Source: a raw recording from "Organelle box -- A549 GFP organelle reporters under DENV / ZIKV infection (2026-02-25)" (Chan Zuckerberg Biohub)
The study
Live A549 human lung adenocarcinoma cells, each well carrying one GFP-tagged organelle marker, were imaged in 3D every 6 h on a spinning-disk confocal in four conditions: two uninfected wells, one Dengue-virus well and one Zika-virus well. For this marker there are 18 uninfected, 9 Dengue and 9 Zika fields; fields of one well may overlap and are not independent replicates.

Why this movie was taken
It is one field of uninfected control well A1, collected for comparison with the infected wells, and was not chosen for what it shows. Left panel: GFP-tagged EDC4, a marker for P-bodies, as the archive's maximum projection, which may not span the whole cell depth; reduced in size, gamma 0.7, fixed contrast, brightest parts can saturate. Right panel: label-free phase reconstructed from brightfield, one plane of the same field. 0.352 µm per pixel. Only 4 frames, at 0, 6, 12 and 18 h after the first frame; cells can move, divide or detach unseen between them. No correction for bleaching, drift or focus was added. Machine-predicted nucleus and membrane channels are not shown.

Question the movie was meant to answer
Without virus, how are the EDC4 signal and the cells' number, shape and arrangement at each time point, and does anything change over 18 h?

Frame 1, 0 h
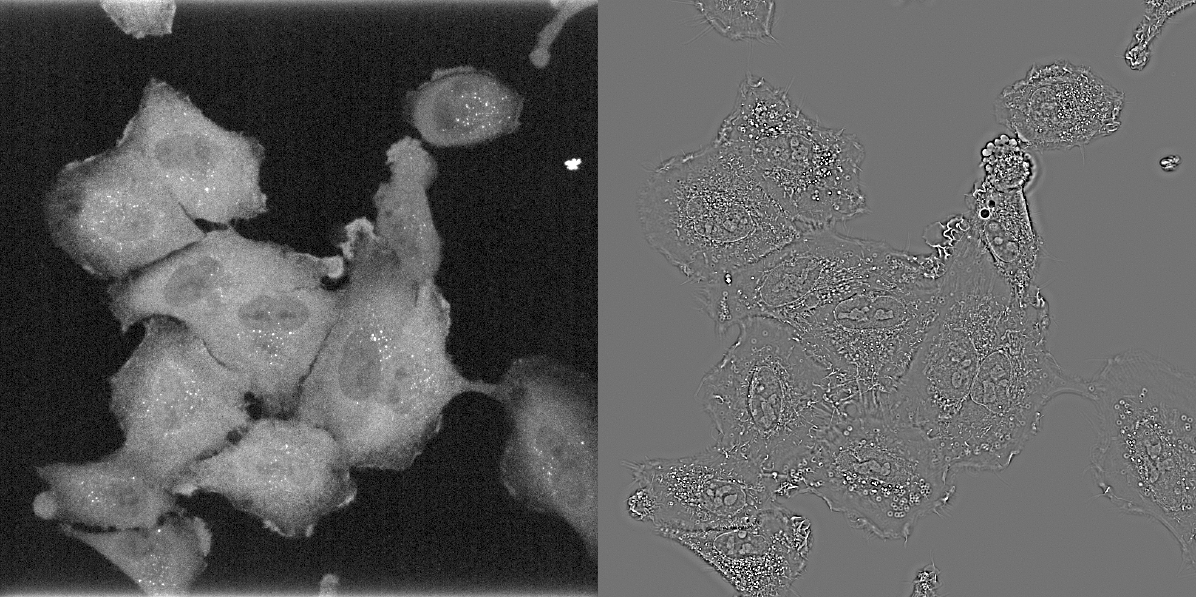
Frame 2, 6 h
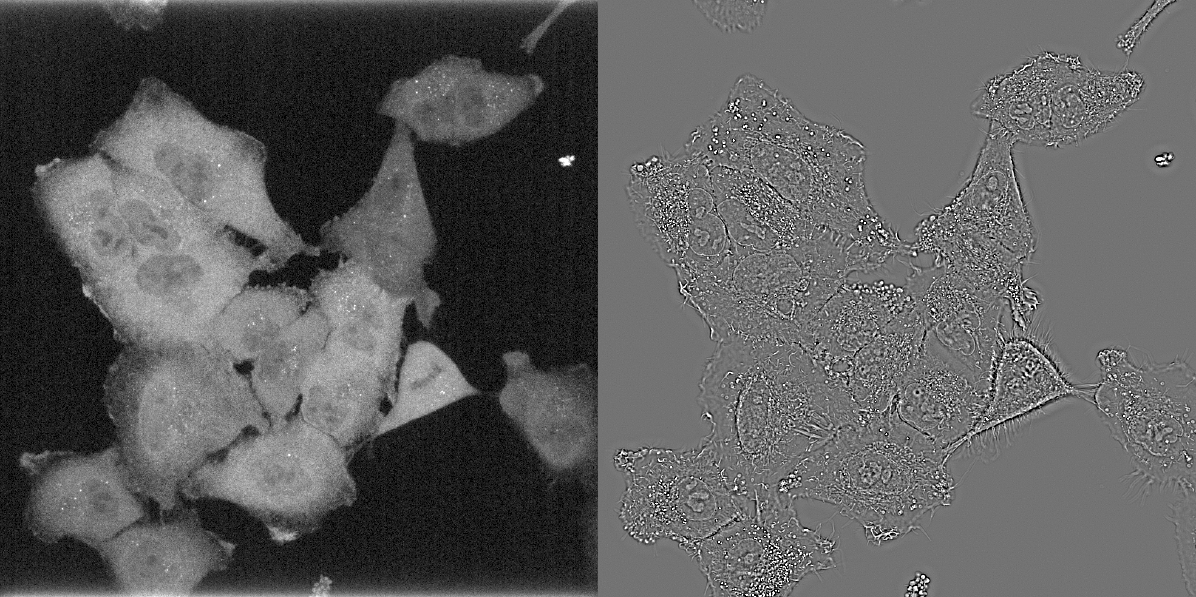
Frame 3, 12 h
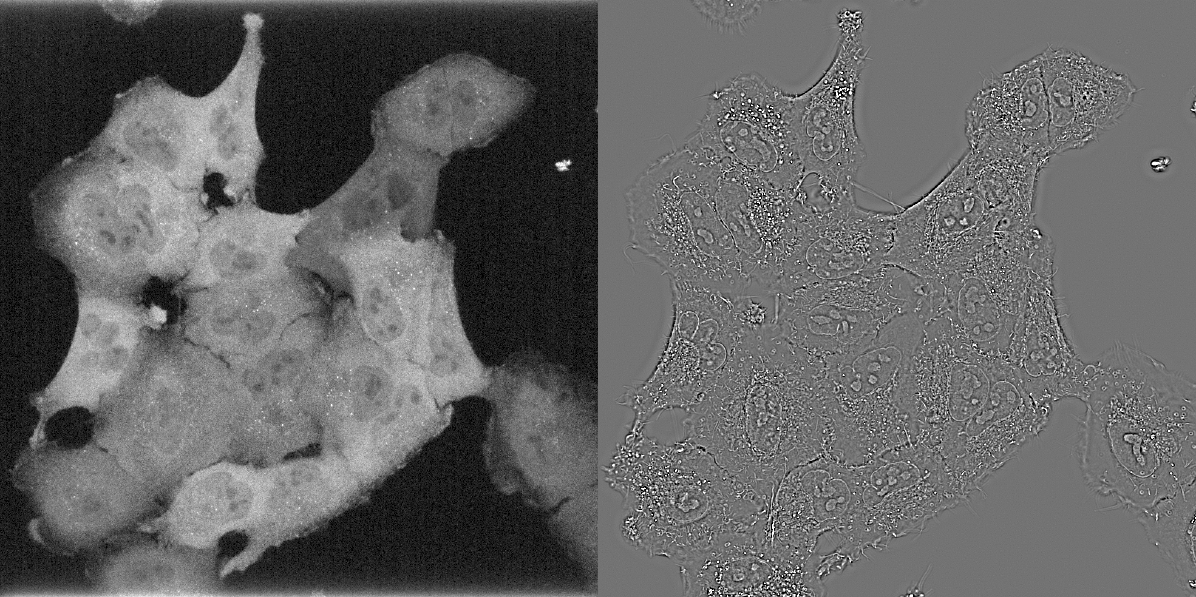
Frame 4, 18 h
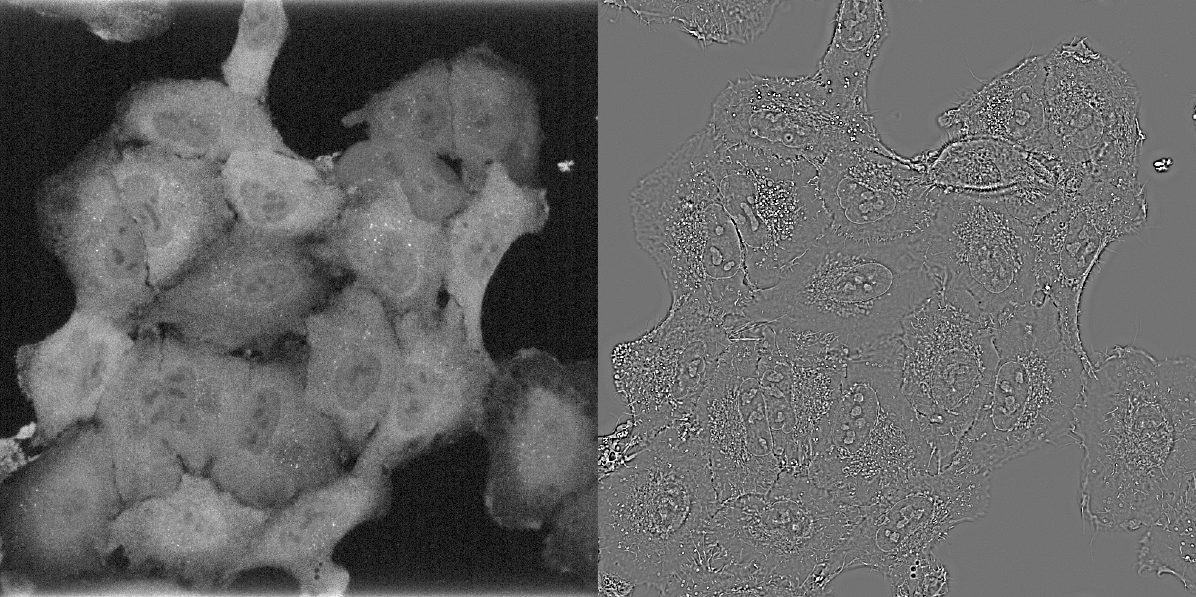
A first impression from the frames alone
Bright EDC4 puncta fall early and stay low while diffuse EDC4 holds until 12 h. Bright puncta drop from about 130 to about 55 by 6 h, then stay near 50 and 45, by one fixed threshold. Diffuse EDC4 does not fall over the first 6 h, which argues against simple bleaching or loss of the protein. A step followed by a plateau differs from a steady decay. Recovery from handling or medium-change stress, which can promote P-bodies, is one possible cause; division and focal depth are others. It matters because an uninfected well already shows a fall that could be mistaken for a viral effect.

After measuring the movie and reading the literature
Bright P-body dots fade within six hours
In uninfected lung cancer cells the brightest dots of a P-body protein became fewer between the first image and the one six hours later while the background glow of the protein held; all six fields examined went the same way, infected wells included, but a stray fluorescent particle faded too, so the cause could be the imaging rather than the cells.

P-bodies are cytoplasmic dots that hold untranslated mRNA; EDC4 is one of their scaffold proteins. The question of cause cannot be settled here: there are no full-depth stacks, no frame before 0 h and no bleaching standard. What can be checked is whether the dots become scarcer, and in this field they do.

At one fixed threshold the dots number 126, 46, 48 and 41 at 0, 6, 12 and 18 h, against a noise control of 13, 13, 21 and 14. Cell area and diffuse EDC4 did not change in the first 6 h. The bootstrap interval of the drop excludes zero at three thresholds. Bright dots fall steeply (45 to 5) and faint ones mildly (285 to 205), so much of the loss is dimming below threshold. The plateau holds for bright dots only; faint dots per cell area keep declining.

Dot density falls from 0 to 6 h in 6 of 6 fields, three of them uninfected, from four wells. Only 2 of 6 are clear at all three thresholds, and the second field of the same well is clear at none. Of eight traced cells, net dots fell in eight, but the brightest dots lost contrast clearly in five. The early fall therefore needs no virus, and infected wells should be compared with the matched control time. In the Zika field a very large cell later gained bright dots, which shows the detector registers a rise.

The reader took steady diffuse EDC4 as evidence against bleaching. That argument is weak, because a fluorescent particle lying off the cells faded to about 0.58 over the same interval. It is one object of unknown dye. Dimming the first frame's dots by a similar factor roughly gives the second frame's counts in the main field, but fits other fields poorly. Simple defocus is disfavoured: enough blur would widen dots to at least 1.15 µm, whereas they measure 0.79 to 0.94 µm at 6 h, slightly wider than at 0 h. Dots left outside the projected depth would escape this test, so the maximum projection could still have produced part or all of the fall.

Division contributes in at least one cell, which has one nucleus and then two as its dots halve. In U2OS cells P-bodies dissolve in mitosis and are fewer in G1 (PMC3534667). Cells without signs of division also lose dots. Recovery from handling fits the shared timing but is untested.

The observation is confirmed; its explanation remains open. Full-depth stacks, a stable fluorescent standard and a well-equilibrated first frame would decide it.

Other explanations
1. Real partial dissolution of P-bodies after a disturbance shared by all wells at the start (handling, medium, temperature), about 35%. For: same direction in four wells, diffuse signal held, unequal cells, dot width far below a defocus prediction. Against or missing: no earlier frame, no handling record, a non-cellular particle fades too. The test, freshly handled against equilibrated wells, cannot be run here.
2. Cell division, cell-cycle mix or density, about 20% as main cause. For: one main-field cell shows one nucleus then two as dots go 20 to 10; a cell with a metaphase-like bar at 6 h shows no obvious dots; P-bodies disassemble in mitosis and are fewer in G1 (PMC3534667). Against: cells with no visible sign of division lose dots, e.g. a B1 cell 12 to 6 and a Dengue-well pair 26 to 12 raw. Identity across 6 h gaps is by eye and division was not seen. Dilution by growing cell area cannot explain the main field (area constant) but adds to density falls elsewhere.
3. Counting noise alone: rejected in the main field (noise control 13 and 13; intervals exclude zero). Not excluded for the second A1 field taken alone.
4. Virus as cause of the early fall: not needed, since 3 of 3 uninfected fields in two wells show the direction.

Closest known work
Nearest: PMC3534667 (opened, passages read). Live GFP-Dcp1a and anti-Hedls (EDC4) staining in U2OS: P-bodies vanish before mitosis, reassemble in cytokinesis, and rise from 4±2 in G1 to 7±3 in S/G2. Same: dot number changes over hours in untreated cells. Differs: single-cell cycle effect, another cell line, no culture-wide fall after the first image. Left as new: only the shared early fall in this dataset, with cause unknown.
PMC9987799 (opened, passages): P-bodies dissociate with inhibitors of mRNA synthesis or loss of components including EDC4; no untreated time course seen in the passages. PMC3528736 (opened, passages): riboflavin and pyridoxal speed EGFP bleaching in medium; bears on the bleaching rival. PMC10978804 (not opened, abstract): stress granules and P-bodies accumulate during stress. No report of a start-of-imaging fall of EDC4 dots turned up.

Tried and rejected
Negative-peak noise control, five thresholds, locally normalised thresholds (per-field intervals at 0 and 6 h overlap in 5 of 6 fields by that stricter measure), bootstrap of the difference, dot-width test against simulated blur, dimming simulation (fits the main field roughly, others poorly), edge-sharpness measures (no consistent change), hand-traced cells and saturation counts. The first report said dots did not broaden; the second width measure shows slight broadening, so that was withdrawn. Simulated noise is approximate and fainter dots bias width. Nuclei were not counted automatically. Searches on density and serum effects returned irrelevant papers, which is no evidence of absence.

